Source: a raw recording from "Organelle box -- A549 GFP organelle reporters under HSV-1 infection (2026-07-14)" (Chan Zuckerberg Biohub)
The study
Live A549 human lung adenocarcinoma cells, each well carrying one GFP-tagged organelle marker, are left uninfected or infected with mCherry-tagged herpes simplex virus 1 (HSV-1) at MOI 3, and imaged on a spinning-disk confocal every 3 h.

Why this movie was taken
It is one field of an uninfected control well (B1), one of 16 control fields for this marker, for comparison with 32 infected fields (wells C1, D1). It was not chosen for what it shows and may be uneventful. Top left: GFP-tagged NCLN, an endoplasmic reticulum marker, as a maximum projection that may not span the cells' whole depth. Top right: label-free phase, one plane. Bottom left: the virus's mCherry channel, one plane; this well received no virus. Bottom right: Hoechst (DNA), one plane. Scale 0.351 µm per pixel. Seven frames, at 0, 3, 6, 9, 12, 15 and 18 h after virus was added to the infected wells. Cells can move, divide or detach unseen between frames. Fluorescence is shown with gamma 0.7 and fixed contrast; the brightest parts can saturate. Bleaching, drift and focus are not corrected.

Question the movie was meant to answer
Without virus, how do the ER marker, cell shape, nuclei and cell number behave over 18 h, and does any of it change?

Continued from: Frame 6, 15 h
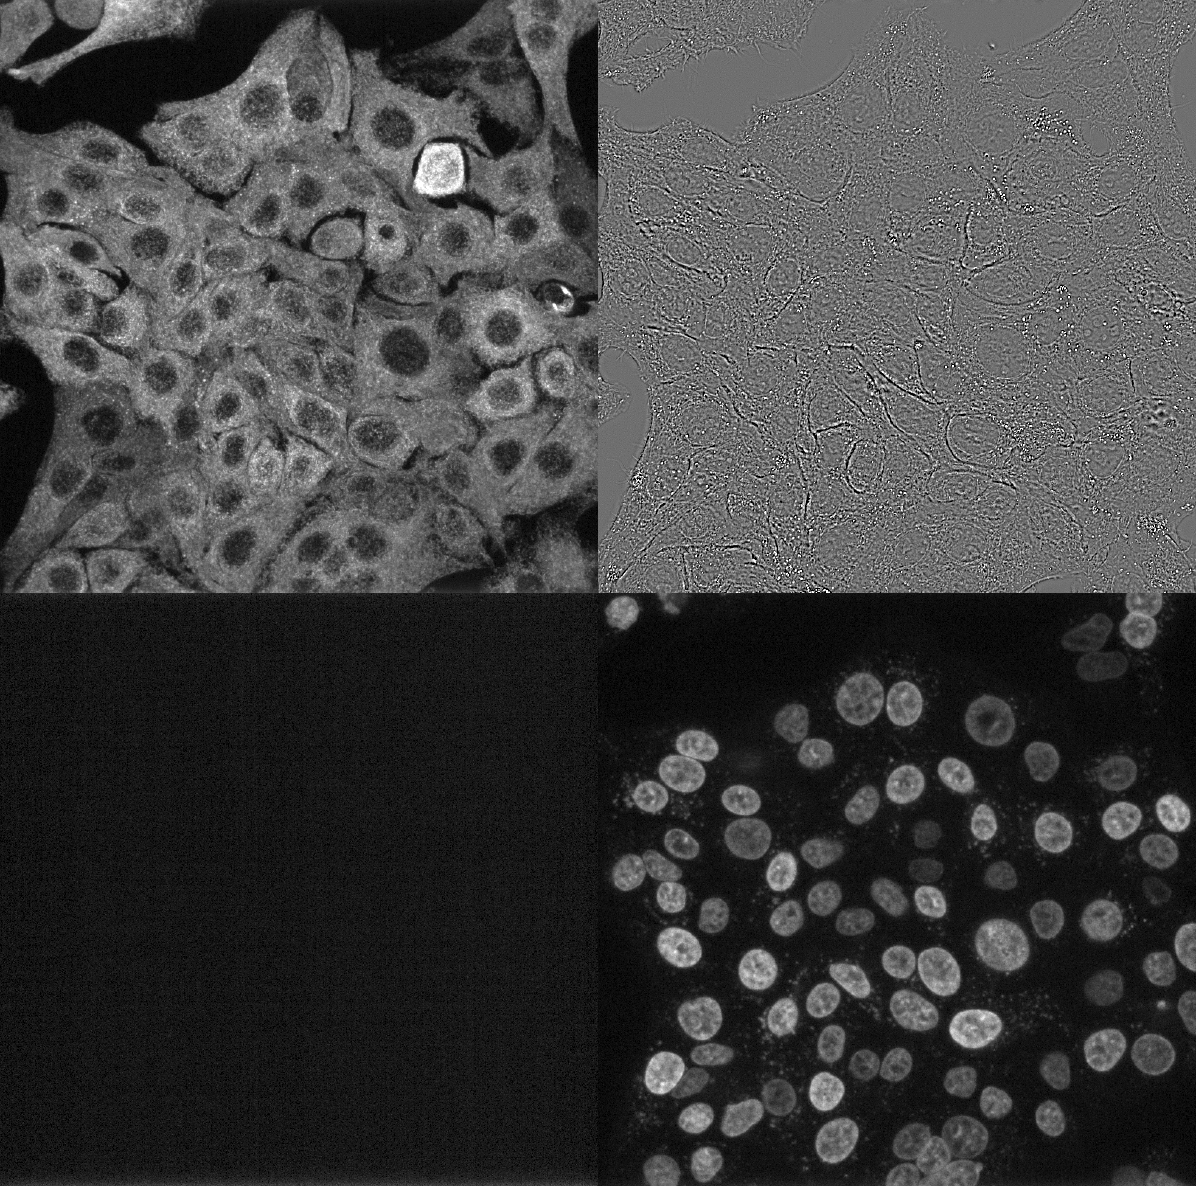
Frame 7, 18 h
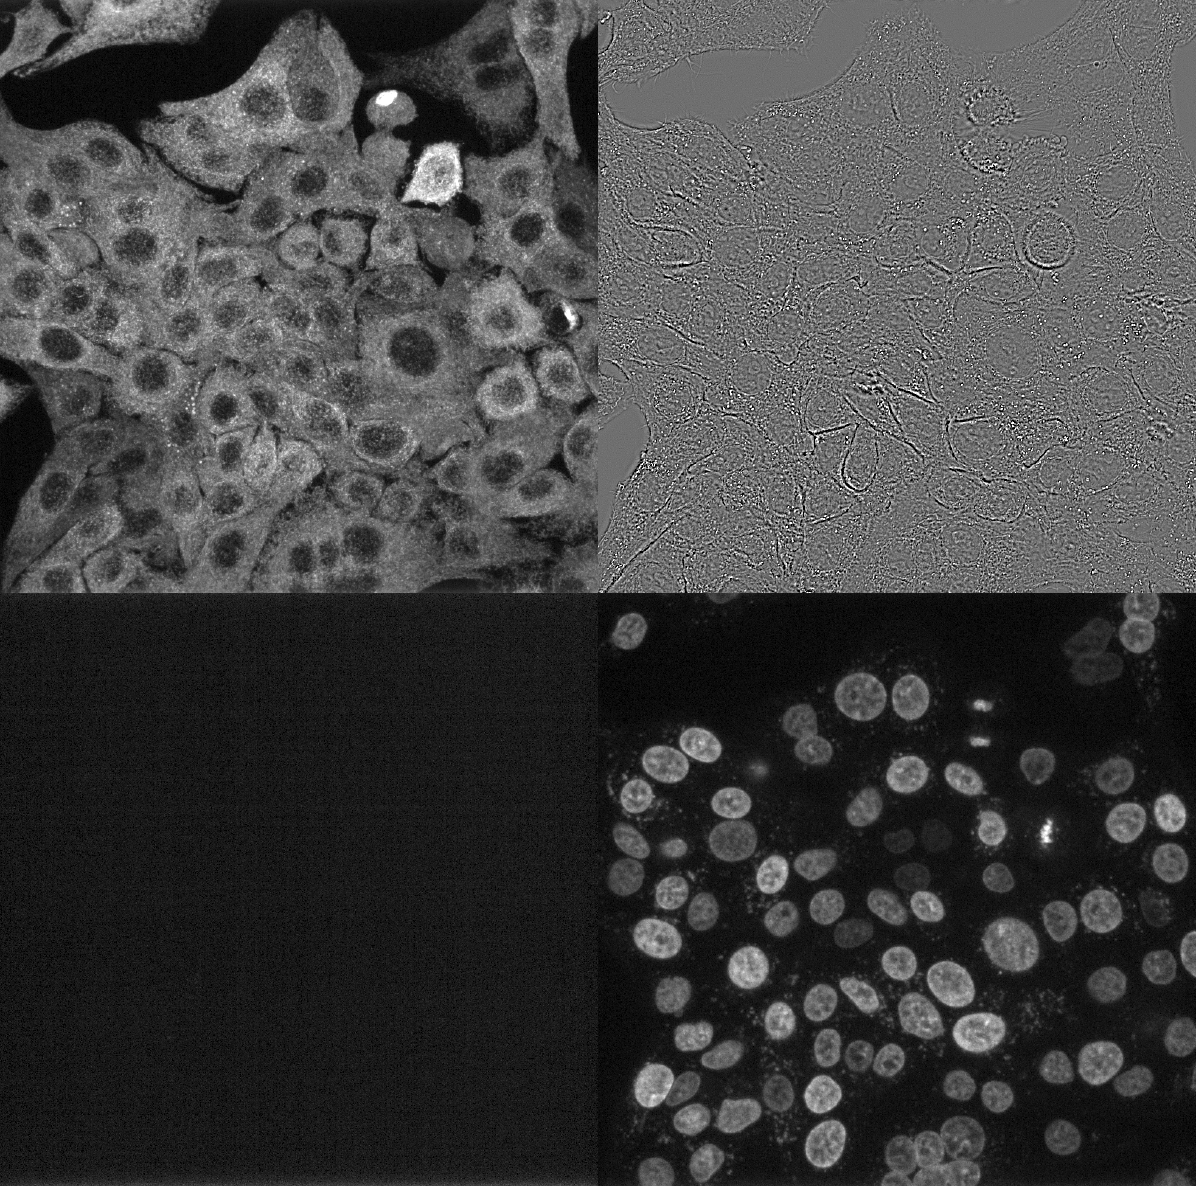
The uninfected island is still dividing at 18 h. The large nucleus beside the upper free edge has become two parallel, compact chromosome bars in a pair of rounded cells, so this cell is in late anaphase or telophase; an intense NCLN-GFP patch on one daughter is unexplained, perhaps adhering debris. A second nucleus, right of centre, is now an edge-on metaphase plate in a rounded cell that NCLN fills only dimly. A faint nucleus near the centre and a large one at the lower left each probably gave rise to two, implying divisions within the gap.

The NCLN-rich polygonal cell has dimmed and spread ragged margins around a clear nucleus, further supporting its viability. The left-edge cell that had respread now shows only a small, blurred nucleus under a smooth outline, so it may be lifting again. The dying cell at the right remains a bright NCLN crescent.

Over 18 h, visible nuclei rose from about 70 to about 87, roughly a quarter, though migration contributes uncertainty. Apart from mitosis, scattered death and focus-related variation, NCLN keeps its ER-like distribution, and no viral mCherry appears.

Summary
These uninfected A549 cells form a cohesive epithelial island that grows by division while each cell keeps an extended ER. NCLN, an ER membrane protein, fills the cytoplasm and largely spares interphase nuclei. At 0 h about 70 nuclei were visible, one probably in early mitosis; by 3 h two daughters had replaced it. Cells caught in mitosis at 6 and 9 h had divided by the next frame, rounding up and then respreading while remaining among neighbours. Divisions were most numerous around 9 to 12 h, and at 18 h one cell was in late anaphase or telophase and another in metaphase. Other divisions are inferred from nuclear pairs that appeared between frames. The cells spread into open substrate, and by 15 to 18 h the gap toward the upper-right neighbours had narrowed. Death was sparse: one rounded cell on the right, over almost no DNA from the start, brightened at 6 to 9 h and then collapsed to an NCLN-bright crescent. Two other bright, rounded cells spread or flattened instead of dying within the first 15 h. About 87 nuclei were visible at 18 h.

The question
The movie answers partly. Without virus, NCLN keeps its ER-like distribution from 0 to 18 h, changing mainly in mitotic and dying cells. Interphase nuclei stay mostly smooth ovals of similar size (median about 125 to 143 µm²), most cells stay spread apart from mitotic rounding (0, 6, 9, 12, 18 h), and cell number rises by roughly a quarter (compare 0 and 18 h), with migration contributing uncertainty. NCLN-positive cells cover about 65% of the field at 0 h and 86% at 18 h. No viral mCherry appears. NCLN level is less certain: the 3 h dimming reversed by 6 h, was absent from a field in another uninfected well and probably reflects focus. Perinuclear NCLN ends about 16% below its start, and two other uninfected fields decline by about 22 to 25%, so bleaching, thinner sampling or real loss is common to controls. Three-hour gaps hide most divisions, and one control field cannot by itself identify viral effects; in one infected field the same measure fell by about two thirds.

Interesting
1. Two NCLN-bright rounded cells recovered a more normal form. The one near the upper edge sat over a lumpy nucleus of about 90 µm² at 0 h, was polygonal by 9 h, had a smooth nucleus of about 140 µm² from 12 h and was spreading at 18 h. The one at the left edge regained a normal-sized nucleus by 6 h and was spread at 15 h, though it may be lifting at 18 h. Both barely moved between frames, so misassignment is unlikely. They may have recovered from stress or finished attaching; other work shows cells can survive even executioner caspase activity (PMC5655817), which nothing here reports. Confidence is moderate for the recovery, low for its cause; frequent z-stacks with caspase and ER-stress reporters would test this.

2. A few central nuclei stay Hoechst-dim, and around 18 h one probably gave two dim daughters. The cells may sit out of plane, or export dye: other work sorts a Hoechst-low side population with raised ABCG2 expression from A549 cells (PMC2234429). The dimness is clear, the cause is not; z-stacks and an ABCG2 inhibitor would separate these.

3. Hoechst puncta persist outside nuclei, notably around a left-edge nucleus. They could be mitochondrial DNA, dye in lysosomes or mycoplasma, which would matter for infection comparisons. The puncta are clear, their identity uncertain; mitochondrial and lysosomal co-labelling plus mycoplasma PCR would decide.

